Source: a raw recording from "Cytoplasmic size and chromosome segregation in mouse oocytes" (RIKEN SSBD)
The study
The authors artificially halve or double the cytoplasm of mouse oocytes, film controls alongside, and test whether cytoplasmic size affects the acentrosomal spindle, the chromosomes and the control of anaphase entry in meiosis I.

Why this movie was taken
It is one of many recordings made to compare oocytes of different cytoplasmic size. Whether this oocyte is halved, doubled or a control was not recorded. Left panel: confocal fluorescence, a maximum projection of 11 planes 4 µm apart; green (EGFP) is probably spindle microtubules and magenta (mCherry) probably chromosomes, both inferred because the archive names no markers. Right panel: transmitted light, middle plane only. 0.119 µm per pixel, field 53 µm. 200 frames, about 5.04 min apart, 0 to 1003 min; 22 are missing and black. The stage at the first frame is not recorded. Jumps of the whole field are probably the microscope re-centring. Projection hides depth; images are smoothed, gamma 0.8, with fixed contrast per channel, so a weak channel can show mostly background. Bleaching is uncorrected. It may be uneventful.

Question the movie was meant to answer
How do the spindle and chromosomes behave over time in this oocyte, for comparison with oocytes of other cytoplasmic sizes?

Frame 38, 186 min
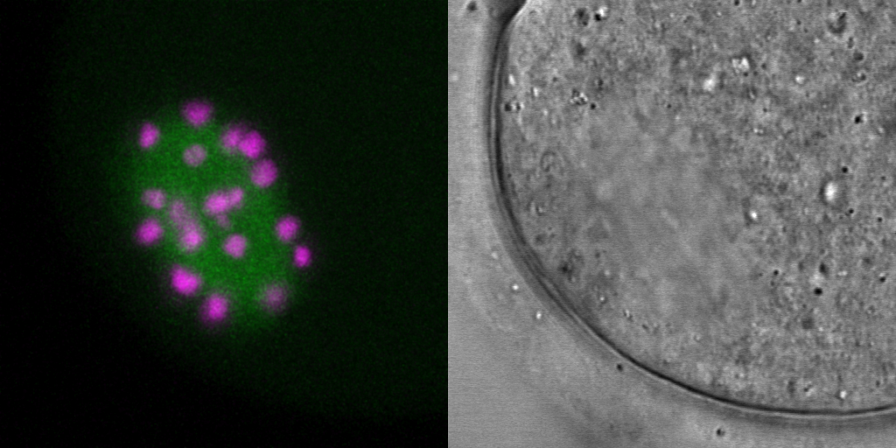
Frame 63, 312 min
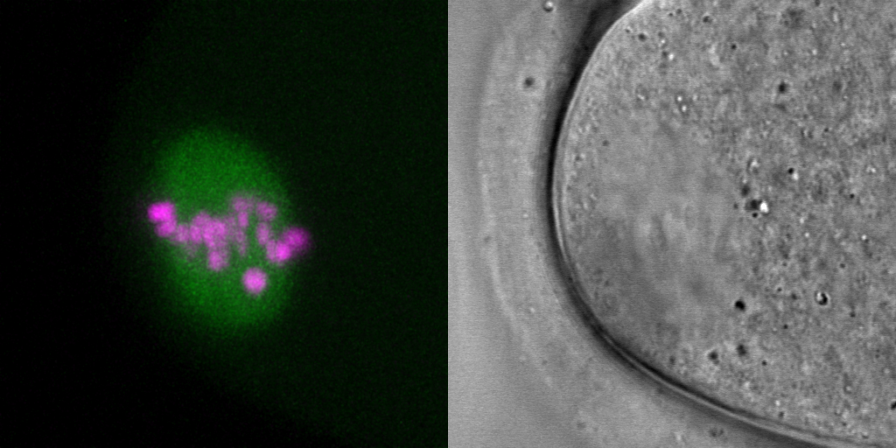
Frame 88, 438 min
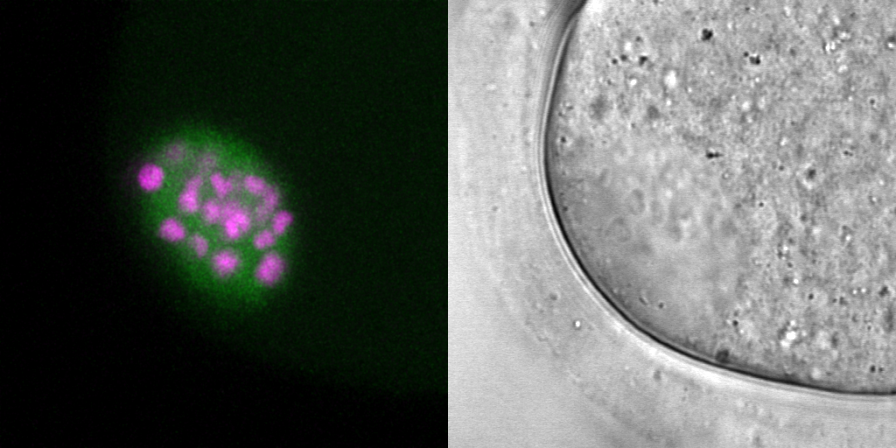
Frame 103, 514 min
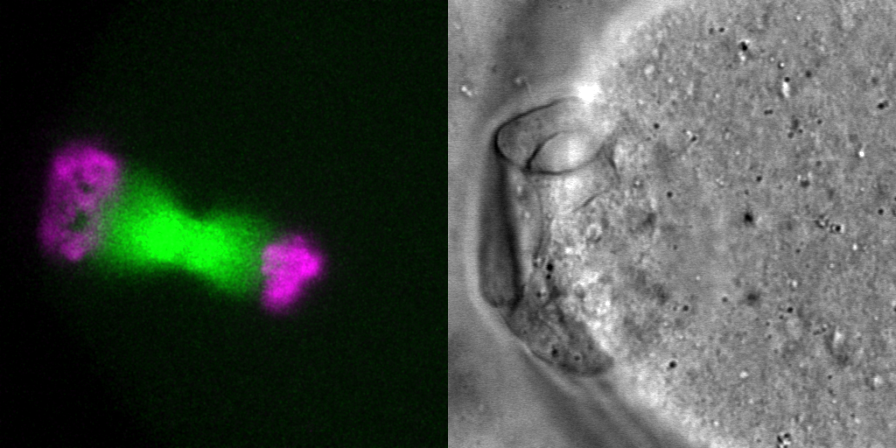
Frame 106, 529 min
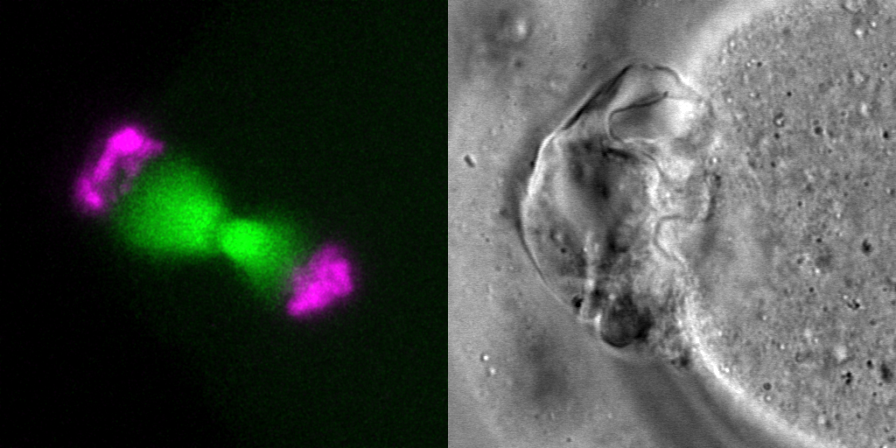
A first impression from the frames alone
Round bivalents stay at the spindle rim until anaphase, and anaphase starts anyway. Seen: at 257 min one round, compact chromosome sits at the spindle edge, off the belt. From 282 to 343 min a similar body is the outermost on that side. From 368 to 454 min two bodies, larger, rounder and smoother than the rest, hold opposite ends of the array, partly outside the reporter outline. At 484 min smaller bodies, some paired, fill the whole array including its ends. Identity is not tracked through every frame, so persistence of the same chromosomes is inferred. Known: tensed bivalents are usually stretched along the axis, and large oocytes are thought to have a permissive checkpoint. Inference: these may be large or weakly tensed bivalents at the spindle margin that do not hold back anaphase. This is directly relevant to cytoplasmic size. They could instead be out of focus or seen end-on.

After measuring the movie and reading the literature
Rounded edge chromosomes split on time at anaphase
In one mouse egg cell, two chromosome pairs at opposite edges of the spindle looked larger and mostly rounder than typical neighbours for nearly two hours, then one clearly and one probably split in the same five-minute step as the rest; whether they were properly pulled was not measured.

The tests that would decide the claim, stretch between kinetochores at anaphase onset, depth in the z-stack and cytoplasmic size class, cannot be run on this copy. What follows concerns one oocyte's anaphase.

In meiosis I, bivalents line up across the middle of the spindle. The first reader saw two round bodies at opposite rims and proposed poorly tensed bivalents that do not delay anaphase.

The bodies are real. In 22 of 22 frames before anaphase (75-96) two bodies hold opposite ends of the array, 16-19 µm apart. They are larger than the typical isolated body (2.90 and 3.16 against 2.54 µm) and usually rounder (upper half in 18/22 and 21/22 frames). Neither is unique. The left one never lies outside the microtubule outline; the right one does in 4/22. In the last frame before anaphase both are inside, by 2.3 and 1.4 µm. Around frames 59-66 the right rim seems to change occupant, so one pair from frame 51 is not supported.

In side view (56-74), the left-end body was short along the axis and wide across it (ratio 0.78) against 1.06 for interior bodies; the right end was 0.90. This repeats in only 1 of 3 other movies. From about frame 75 the array opens out, most likely because the spindle turns towards the viewer, so a bivalent pulled along the line of sight would look round. That turn is inferred: the green outline stays elongated, against a simple end-on turn. No usable view of stretch exists in the last 100 min.

At frame 97 the left body has become a paired or fourfold figure in place, a pair lies near the right one, and the whole array has resolved in the same five-minute step. This suits correctly attached chromosomes but does not measure tension or attachment. Projection could create most of the roundness.

In other movies rim bodies reach the outline in 3 of 3, but persistence to anaphase was shown in none. In one, a body clearly outside rejoined the belt about 30 min before separation.

The source abstract already proposes that large cytoplasm weakens the block to anaphase with misaligned chromosomes; the full paper was unavailable. The nearest opened paper, PMC12457643, reports less stretch of outer chromosomes when Kif11 is reduced and none in controls. A weak response to a few misaligned bivalents is also known.

Verdict: persistent, rounded rim bodies, most simply plate-edge bivalents seen nearly end-on. The checkpoint reading is neither shown nor excluded.

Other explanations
(1) Weakly tensed rim bivalents that fail to delay anaphase: about 15%. For: end bodies axially shorter here and in 1 of 3 other movies. Against: absent in 2 of 3; side view ends at frame 74, more than 100 min before anaphase, so tension at onset is unmeasured; L separates promptly.
(2) Spindle still in plane, chromosomes scattered along it and L and R towards its poles, truly misaligned: about 15%. For: outline elongated nearly along the L-R line. Against: sudden opening of the array; superposed figure at frame 100.
(3) Other, including univalents: about 5%. L resolves into a fourfold or paired figure, against univalents.
Contributing causes, not exclusive: larger chromosomes at the rim (about 45%; summed intensity 1.4-1.7 times others, but a maximum projection does not measure DNA); defocus (explains R's dim wide frames, not L, which is bright and large); turnover of rim occupants (apparent on the right in 59-66, unlikely in 75-96).

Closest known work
Nearest opened: PMC12457643 (by passages), Kif11-haploinsufficient mouse oocytes. It cites Takenouchi et al 2024 (not found, a check, not read): chromosomes moving to the inner equator stretch earlier than those remaining outside. In Kif11 conditional heterozygotes outer bivalents stay unstretched; in control metaphase there is no spatial bias in inter-kinetochore distance. Same: inner/outer difference at the equator. Different: 3D kinetochore measurement versus projected body outlines here; its control result argues against a persistent deficit. Left as new: only a descriptive case, two rounded rim bodies up to the frame before anaphase in one oocyte.
PMC3898714 (by passages): meiosis I unaffected by rare achiasmatic chromosomes or misaligned bivalents. Different: misalignment is not shown here.
PMC3220673 (one passage): by its title, a single bivalent efficiently inhibits cyclin B1 degradation; contrasts with the permissive reading.
PMC6341045 (abstract only): large chromosomes at the plate edge in many animals and plants; different organisms.
PMC7253481 (header only): no use.

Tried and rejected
Automatic nearest-neighbour tracking failed: it drifted to interior bodies (L-R distance fell to 6 µm), so its sizes, ranks and axial offsets were discarded, including ranks that showed L and R as unremarkable; axial alignment in side view therefore remains unmeasured. Positions were re-seeded by eye. Gaussian fits often split one body in two and were not used for size in the end-on frames; the side-view widths still rest on such fits. Oocyte diameter from the green boundary gave about 54-60 µm for the other movies but 47-72 µm here, so size class could not be assigned.

Projection: a maximum projection can make bivalents pulled along the line of sight look round, hide depth so that a body appears inside or outside the spindle, and merge crowded interior bodies, inflating or splitting their fitted size. With 4 µm planes it also blurs bodies between planes. It could produce most of the roundness and part of the rim/interior contrast; it is unlikely to produce the two bodies' persistence or the change at frame 97.

